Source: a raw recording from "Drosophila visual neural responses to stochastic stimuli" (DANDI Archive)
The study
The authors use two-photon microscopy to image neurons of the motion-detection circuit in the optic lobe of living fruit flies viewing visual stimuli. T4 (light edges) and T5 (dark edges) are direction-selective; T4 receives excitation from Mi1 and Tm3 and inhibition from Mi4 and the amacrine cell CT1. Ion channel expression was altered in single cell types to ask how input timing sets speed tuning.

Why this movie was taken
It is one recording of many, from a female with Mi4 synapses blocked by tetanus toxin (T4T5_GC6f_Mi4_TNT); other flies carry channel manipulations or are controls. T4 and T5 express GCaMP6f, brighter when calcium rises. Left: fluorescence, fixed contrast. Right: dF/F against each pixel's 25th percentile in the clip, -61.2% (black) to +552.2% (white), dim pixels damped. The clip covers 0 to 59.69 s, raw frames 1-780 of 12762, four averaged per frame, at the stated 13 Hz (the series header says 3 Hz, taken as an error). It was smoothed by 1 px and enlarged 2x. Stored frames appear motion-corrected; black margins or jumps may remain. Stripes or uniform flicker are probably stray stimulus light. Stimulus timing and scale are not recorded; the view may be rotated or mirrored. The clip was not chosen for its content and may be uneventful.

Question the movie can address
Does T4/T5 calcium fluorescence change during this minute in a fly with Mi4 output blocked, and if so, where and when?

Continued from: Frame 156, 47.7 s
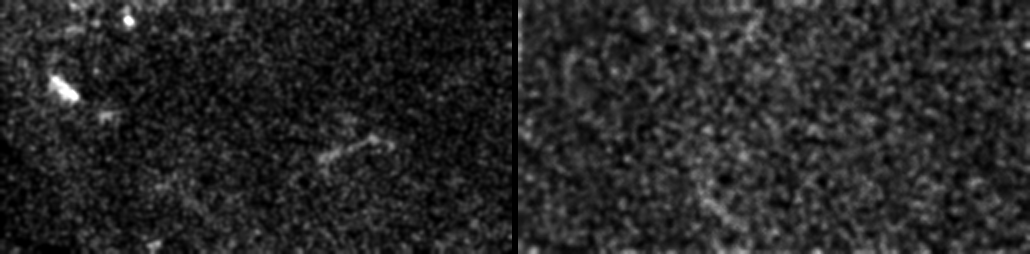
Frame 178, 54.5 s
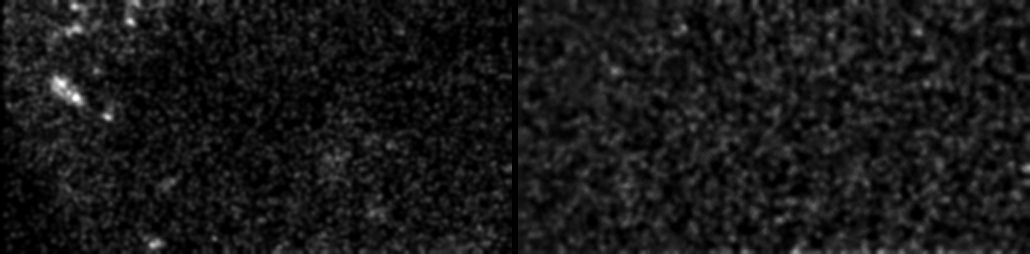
The fourth T4/T5 wave fades out as it nears the bright neurites, and the population is then quiet to 54.5 s. The oblique strand seen at 47.7 s gives way to a weak diffuse rise at 48.0 s, and at 48.3-48.6 s a small patch beside the bright neurites is faintly active, about where the first two waves began. The inward wave therefore probably crossed the same stretch of tissue, weakly, with no rise in the margin band beyond. The signal is near the noise, so this last step is less certain than the mid-field response.

Processes near the border may be weakly active twice: a faint strand at 48.9 s and a diffuse patch at a different site at 51.1 s. Each appears only once, so a weak local response, focus change or noise all remain possible.

The curved mid-field neurite fades and breaks up without a dF/F rise, so it is probably at rest and drifting slightly in focus. Stray screen light falls to its floor by about 51 s and stays there, so a dark edge has probably finished crossing and left the screen dark. Mi4 block again produces no obvious rebound.

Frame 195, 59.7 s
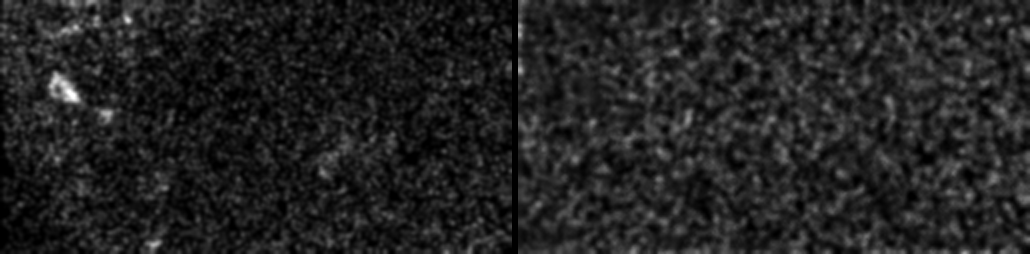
The T4/T5 population stays at rest to the end of the clip, with no dF/F rise that holds its place or advances. A new stimulus has probably begun, however. The lift in dF/F and raw signal across the whole field starts at about 57.5 s and grows to 59.7 s; it has no neurite shape and repeats the rise in stray light seen from about 8.6 s, so the screen is probably brightening again. In the first wave calcium rose about 2.5 s after the light began to climb, so a response here would be due only at about 60 s. Its absence is expected and says nothing against visual drive. Some other flies of this series are already active at 58-59.7 s.

The curved mid-field neurite remains faintly visible without a matching dF/F rise, so it is probably at rest.

Over the minute, T4/T5 processes fired in four brief, local waves: two outward, as screen light rose and then fell, and two inward, again as it rose and then fell. With Mi4 output blocked the cells remain excitable, follow edges in both directions and return to rest; whether their timing or tuning is subtly altered needs more controls and stimulus records.

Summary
T4 and T5 neurons detect moving light and dark edges. Each cell views a small part of visual space, so a passing edge should depolarise neighbours in turn, and GCaMP6f reports the resulting calcium entry. In this fly, tetanus toxin blocks Mi4 output, removing one inhibitory input to T4 and leaving CT1 and C3 [PMC6338461].

Apart from a weak, brief rise along the curved tissue margin at 0.3-0.6 s, the labelled processes rested until about 11 s. The first wave (11.1-14.5 s) began beside the bright neurites, crossed mid-field and left at the far border; the margin band responded too. The second (23.7-26.2 s) took the same outward path without the margin band. The third (33.2-36.0 s) ran inward from the border and swept the margin band in reverse. The fourth (45.5-48.6 s) ran inward and faded near the bright neurites, again without the band. Local responses lasted about 0.65-0.75 s at half height, with quiet between waves. Stray screen light rose around the first and third waves and fell around the second and fourth, and other flies responded at similar times. The likely cause is a light edge then a dark edge moving one way, followed by a light and a dark edge moving back.

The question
Yes: T4/T5 calcium fluorescence changes, in four local waves at the times above. Quiet processes at 0.0 s contrast with an active beaded strand near the border at 13.2 s and an intense border focus at 33.5 s, both present in raw fluorescence and dF/F. Activity is absent again at 44.0 and 59.7 s; at the end the screen is brightening once more, but too late for a response to be due. Stray light lifts dF/F evenly by about 60% in bright periods and is not calcium. Steady bright neurites make tissue movement an unlikely explanation. Cell type and layer are inferred, not labelled. Local response duration was about the same in one control fly (0.5-0.7 s), but with a single control, imaged in a different plane, the movie cannot show whether Mi4 block changed response strength, timing or tuning.

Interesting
First, the two outward waves used largely the same mid-field and border processes, and the inward waves used mostly different ones lying beside them. This suggests that subtypes preferring opposite directions are still separate, as in adjacent lobula plate layers, with Mi4 blocked; one control fly showed a similar split. I am fairly sure of the separation, less sure that tuning is normal. Measuring single terminals with edges in both directions, in Mi4-blocked and control flies, would test this.

Second, the margin band responded only when screen light rose, and to both directions. It is probably T4 dendrites in the innermost medulla layer, where the subtypes intermingle, since T4 answers light edges and T5 dark ones [PMC7069908]. Confidence is moderate. T4-specific drivers or a layer marker would settle it. If so, the first and third waves are where an effect of Mi4 block should be sought.

Third, the brightest neurites kept high fluorescence with no clear dF/F response, even as waves passed beside them. They could hold high resting calcium, carry more indicator, lack drive or be unhealthy; I cannot choose among these. Calcium-independent co-labelling, lifetime imaging and varied stimuli would help.

